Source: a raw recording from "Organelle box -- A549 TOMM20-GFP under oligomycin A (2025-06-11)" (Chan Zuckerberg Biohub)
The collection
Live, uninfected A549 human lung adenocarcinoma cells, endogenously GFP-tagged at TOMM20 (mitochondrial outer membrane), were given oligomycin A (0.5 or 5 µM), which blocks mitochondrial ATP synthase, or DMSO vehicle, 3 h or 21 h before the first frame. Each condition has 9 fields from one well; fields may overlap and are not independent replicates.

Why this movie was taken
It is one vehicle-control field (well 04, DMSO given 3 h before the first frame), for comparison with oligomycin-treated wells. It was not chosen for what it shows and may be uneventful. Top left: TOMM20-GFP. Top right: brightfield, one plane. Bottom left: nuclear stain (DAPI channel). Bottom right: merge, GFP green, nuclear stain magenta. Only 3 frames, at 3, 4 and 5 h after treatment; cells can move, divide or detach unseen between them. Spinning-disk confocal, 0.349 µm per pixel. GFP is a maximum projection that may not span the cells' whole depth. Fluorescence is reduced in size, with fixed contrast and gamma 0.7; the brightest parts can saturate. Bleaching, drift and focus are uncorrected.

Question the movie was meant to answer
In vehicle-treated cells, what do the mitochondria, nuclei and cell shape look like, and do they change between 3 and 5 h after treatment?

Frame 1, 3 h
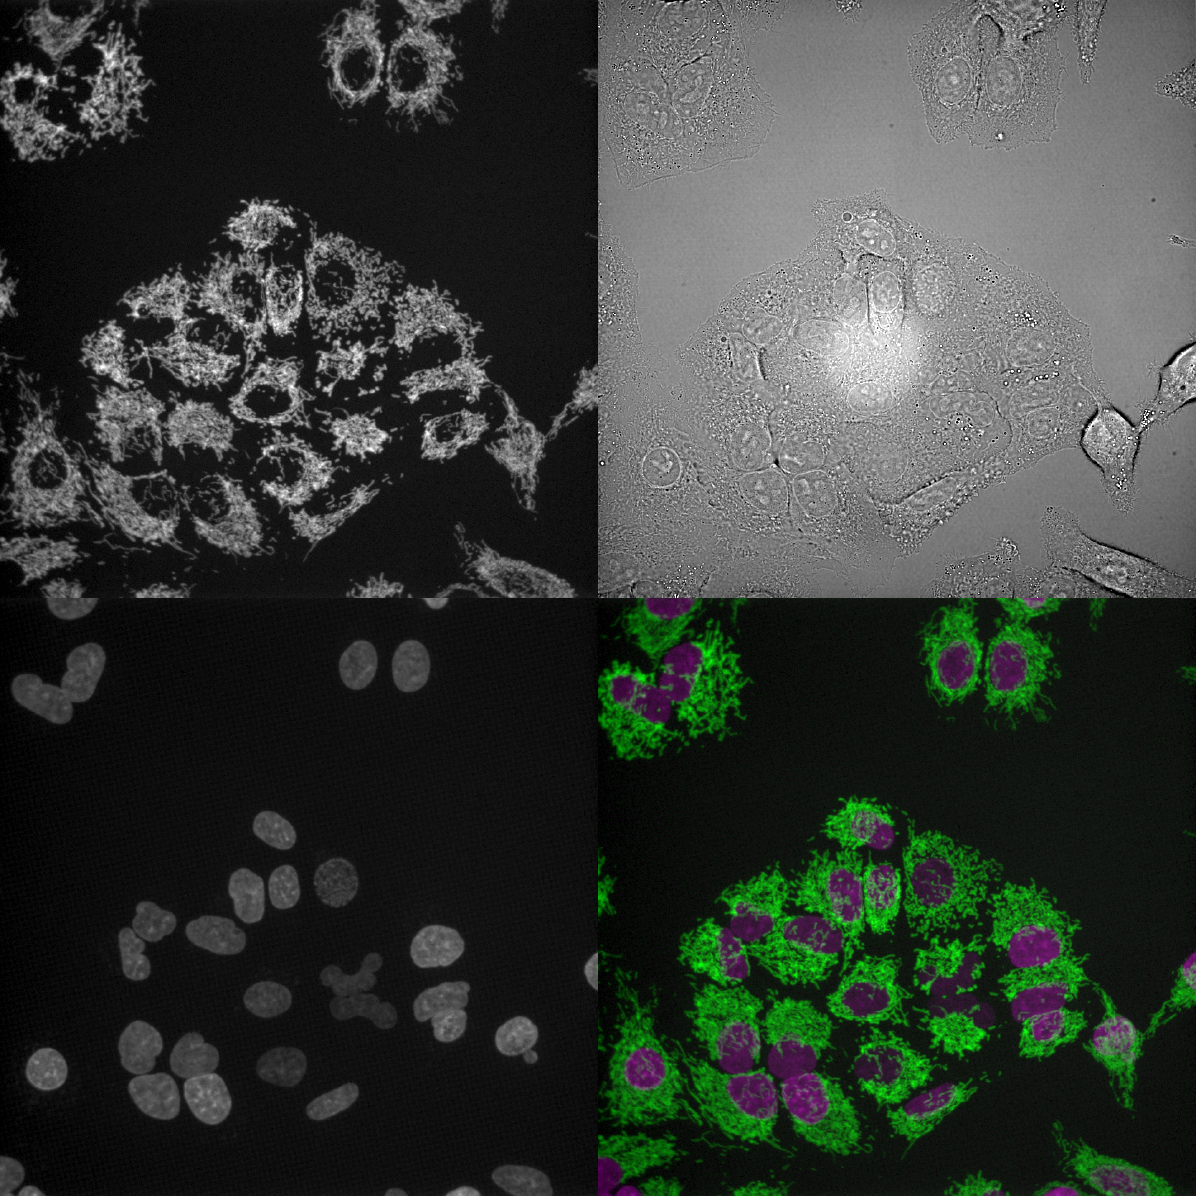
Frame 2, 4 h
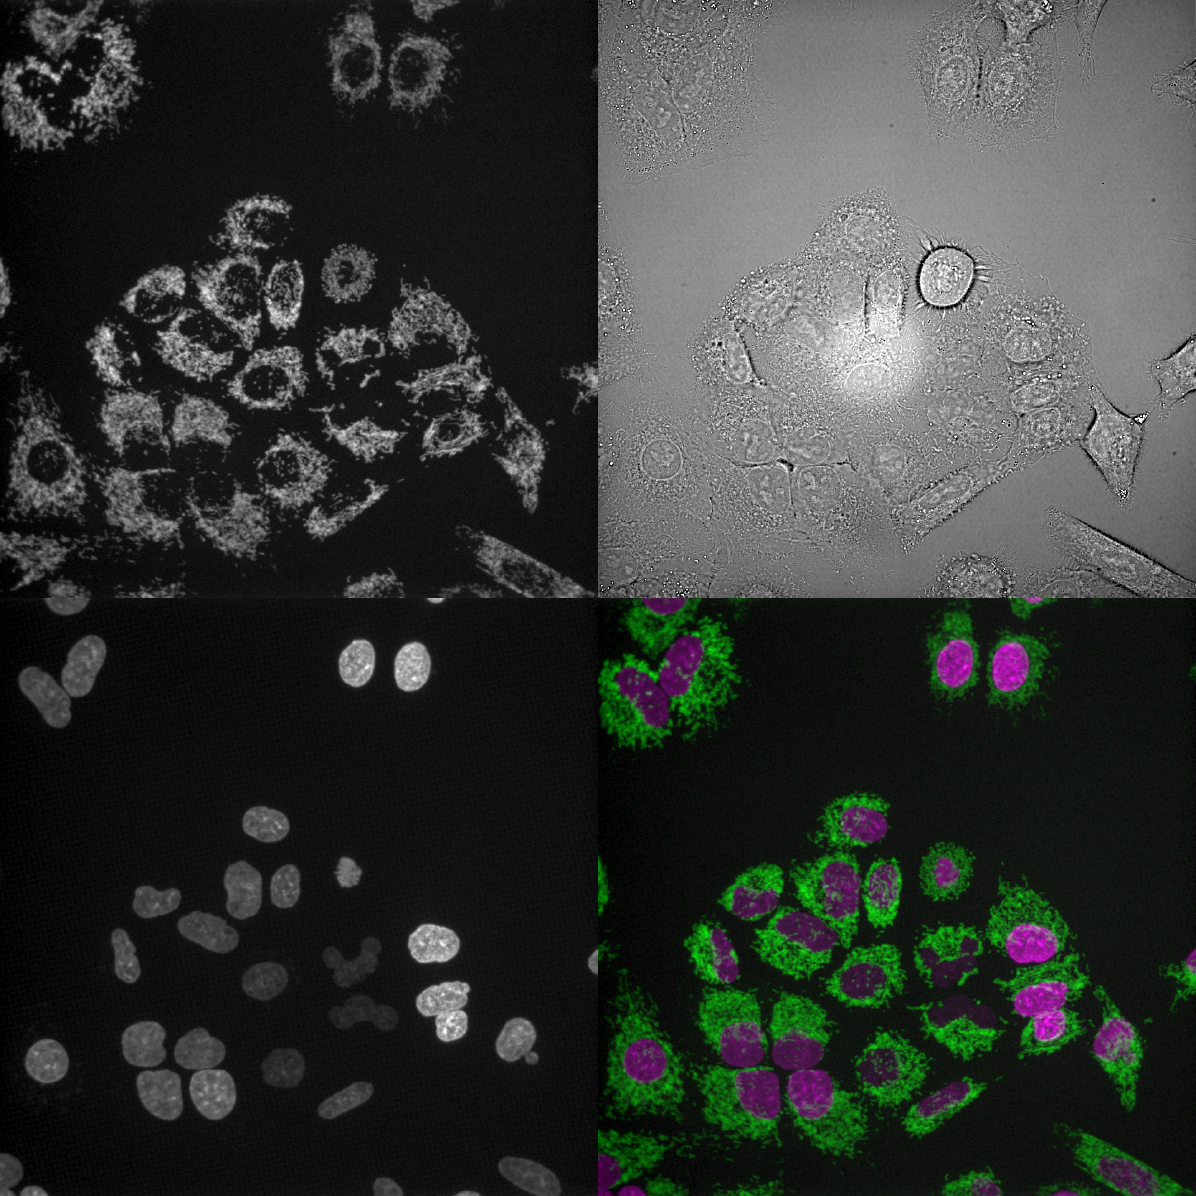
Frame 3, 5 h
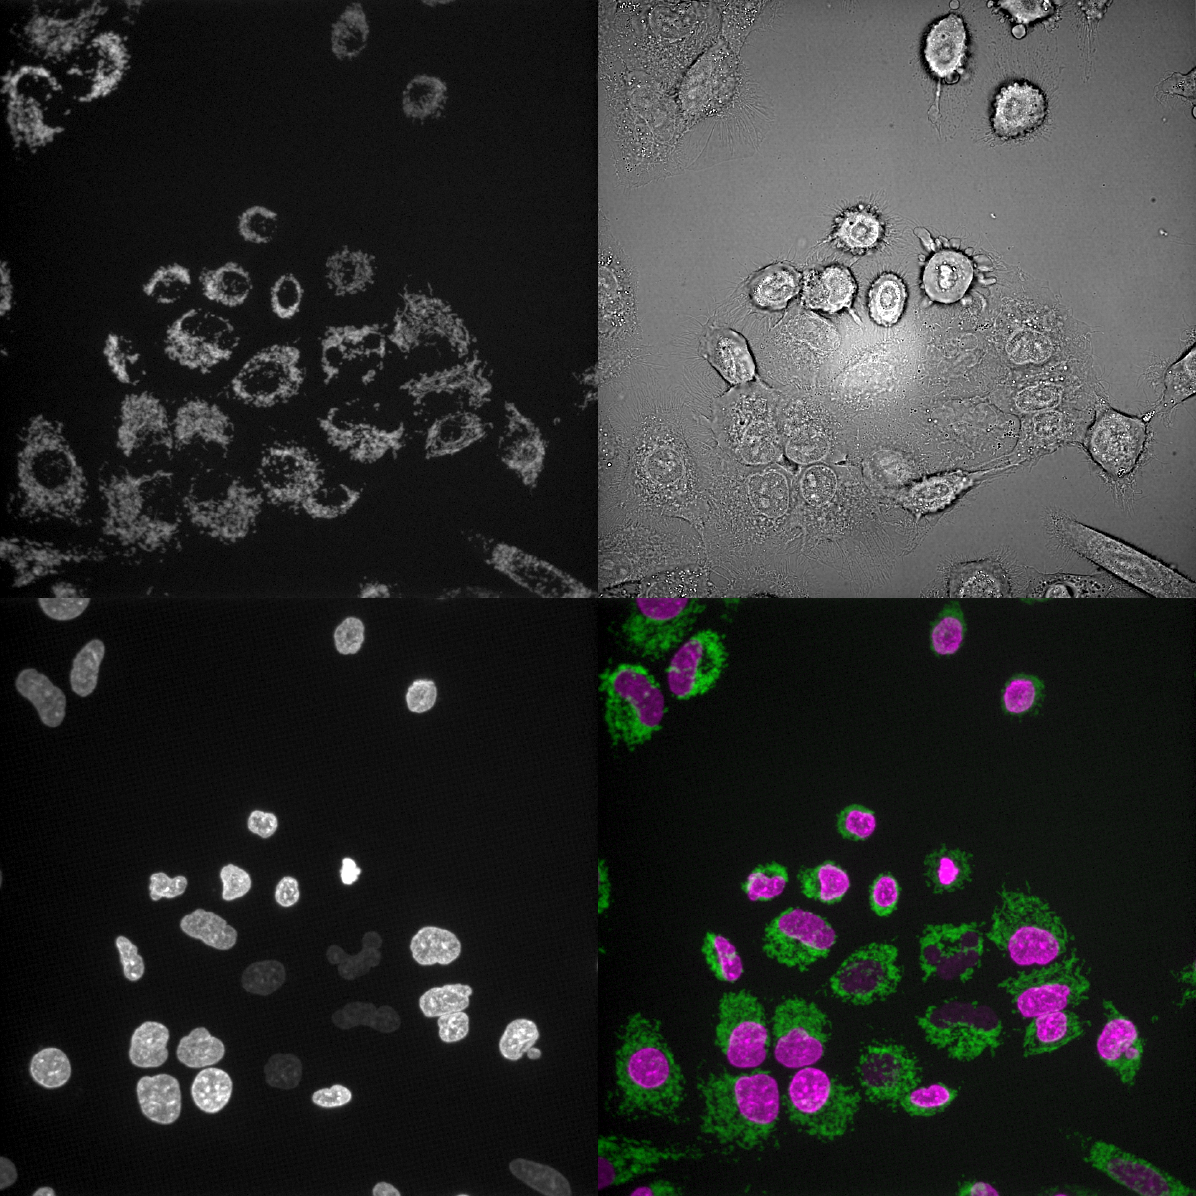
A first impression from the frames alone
Cells that exclude the DNA dye are neighbours, resist dye gain and stay spread. Seen: the four dimmest interphase nuclei form a loose local group, remain dim for all three frames while most nuclei brighten, and all belong to cells that are still flat at 5 h. Established: ABC transporters such as ABCG2 export Hoechst-type dyes. Inference: their proximity suggests a shared, perhaps inherited, high-efflux state that limits dye and light damage. Alternatively, stressed cells may gain dye because efflux fails, so low dye would mark health and not cause it. Four cells are too few to establish a clone or protection.

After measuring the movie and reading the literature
Four dim nuclei stay dim in flat cells
In one untreated field, four neighbouring cells held little DNA dye, gained none over two hours and did not contract, but in other fields of the same well 8 of 14 equally dim nuclei at least nearly doubled their dye signal and 5 of those contracted, so a faint nucleus does not mark a protected cell.

First, what counts against the finding: the tests that would show efflux, kinship or protection (inhibitor, lineage, transporter and total-DNA stain, no-dye well) cannot be run here, and the one that can, initial dye against fate in other fields, came out against it.

Seen. Four of four named nuclei in this vehicle field are the dimmest interphase nuclei at 3 h (51-88 units against 113-213). They lose 6-31% of integrated signal by 5 h, while all 20 other tracked nuclei gain 1.3-2.9-fold. None contracts below a 0.7 area ratio, against 8 of 18 usable others (p about 0.14), though one cell is rounding. They lie about 29 µm apart on average, closer than random sets, but were chosen after looking; an unselected test of initial dimness is null. Saturation, vignetting and odd nuclear area do not explain them. The nuclear channel's projection and focus are undocumented, so absolute levels are uncertain.

Not supported: protection by low dye. In three other fields of the well, only 2 of 14 equally dim nuclei failed to gain; 8 gained more than 1.9-fold and 5 of those contracted. Initially dim cells contracted in 6 of 18 cases against 20 of 64, with no difference at three cut-offs. Raw brightfield contrast at 5 h is lower around initially dim nuclei in every field, which favours the first reader, but it is already so at 3 h and the change does not depend on initial dye.

What remains is narrower. Not gaining dye, rather than starting dim, goes with little change in brightfield: 1 of 12 non-gainers against 36 of 70 gainers showed a rise above 1.3-fold (p=0.012), but p=0.076 without the main movie, and by nuclear area p=0.08 and 0.38. Fields overlap and come from one well, so these p values are optimistic. A sequence from dye gain to contraction fails: early gainers contracted in 3 of 14 cases against 23 of 68, and contracting cells gained mostly in the hour they contracted. My inference is that a static nucleus may mark a cell not yet altered; the cause of alteration is untested.

Known: A549 cells include a fluctuating, ABCG2-correlated low-Hoechst population, and sorted cells of either kind regrow both. Hoechst and light damage are documented. The record has no paper and names no dye. What is left is a true local description of four cells whose proposed explanation does not generalise.

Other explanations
1. Shared high-efflux (ABCG2-like) local state that limits dye and damage, about 0.1. For: 4 of 4 low, static and close; A549 side populations are published. Against: only 2 of 14 equally dim nuclei elsewhere in the well stayed dim. Needed and impossible here: efflux inhibitor, lineage, transporter and total-DNA stain; dye unnamed.
2. Reverse causation: cells keep dye out because they are still healthy, about 0.4, overlapping the best explanation. For: 1/12 against 36/70 in brightfield change. Against: early gain does not predict contraction (3/14 against 23/68).
3. Local physical cause (less dye or light inside the island), about 0.15. Against: the adjacent right-hand nuclei brighten strongly; no radial effect. Dye access is untested.
4. Lower DNA content, nuclear height or focus as a contributor to initial dimness, about 0.2. Cannot alone explain no gain.
5. Saturation, tracking or display artefact, under 0.03 for the four nuclei.

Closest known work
Nearest, PMC5113006 (passages opened): A549 cells, Hoechst 33342 and the ABCG2 inhibitor FTC by flow cytometry; side population 18%, about 2% after passage, back to about 20%, correlated with ABCG2; sorted high- or low-ABCG2 cells regrew both states. Same: cell line and low-dye cells. Differs: no imaging, neighbours or fate. It argues against a permanent inherited state, not against short-term sister similarity. What is left as new is only a four-cell local grouping with no gain.
PMC6123973 (passages opened): live cells efflux Hoechst to varying degrees by cell type; dye and UV cause damage, arrest and death. Differs: endpoint DNA content.
PMC11468280 (passages opened): 57 nM Hoechst inhibits proliferation; phototoxicity not excluded above 4x objectives. Differs: no low-dye survivors in the passages read.
PMC6000669 (abstract only): A549 side population 5.93%, 0.32% with verapamil.
No paper found shows low-dye neighbours resisting rounding.

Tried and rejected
- Vignetting, saturation, unusual nuclear area: rejected.
- Initial brightness as predictor of contraction: null by area in every field (|rho| at most 0.17) and pooled. Measurement in favour of the first reader: raw brightfield contrast at 5 h is lower round initially dim nuclei in all six fields (rho 0.20-0.59; p=0.006 in the 0.5 µM oligomycin-free 21 h DMSO field, the others not below 0.05 after cleaning). The same bias exists at 3 h (rho 0.20-0.62), and initial brightness against change in contrast is null in all six (p at least 0.09), so it looks like a baseline difference.
- My earlier idea that dye gain precedes contraction: dropped, early gainers contracted in 3 of 14 against 23 of 68. The 14 of 14 early gainers (19 of 19 over all fields) that kept over 85% of area at 4 h show only that those rises were not caused by nuclear shrinkage.
- My earlier 'dim nuclei look smooth': true of the two lobed ones (texture ratio 0.58, 0.75) but not the two oval ones (1.12, 1.42).
- Neighbour clustering of initial brightness: positive in 1 of 6 fields (other3, p=0.005).
- The overlap matcher missed main/other4; the shared pair is visible and was dropped from other4. Mitotic, debris and merged tracks were removed, but one merged track in main remains among the gainers in the pooled counts (1 of 70).
- Not tested: dye identity, bleaching rate, 5 µM oligomycin, GFP against dye.

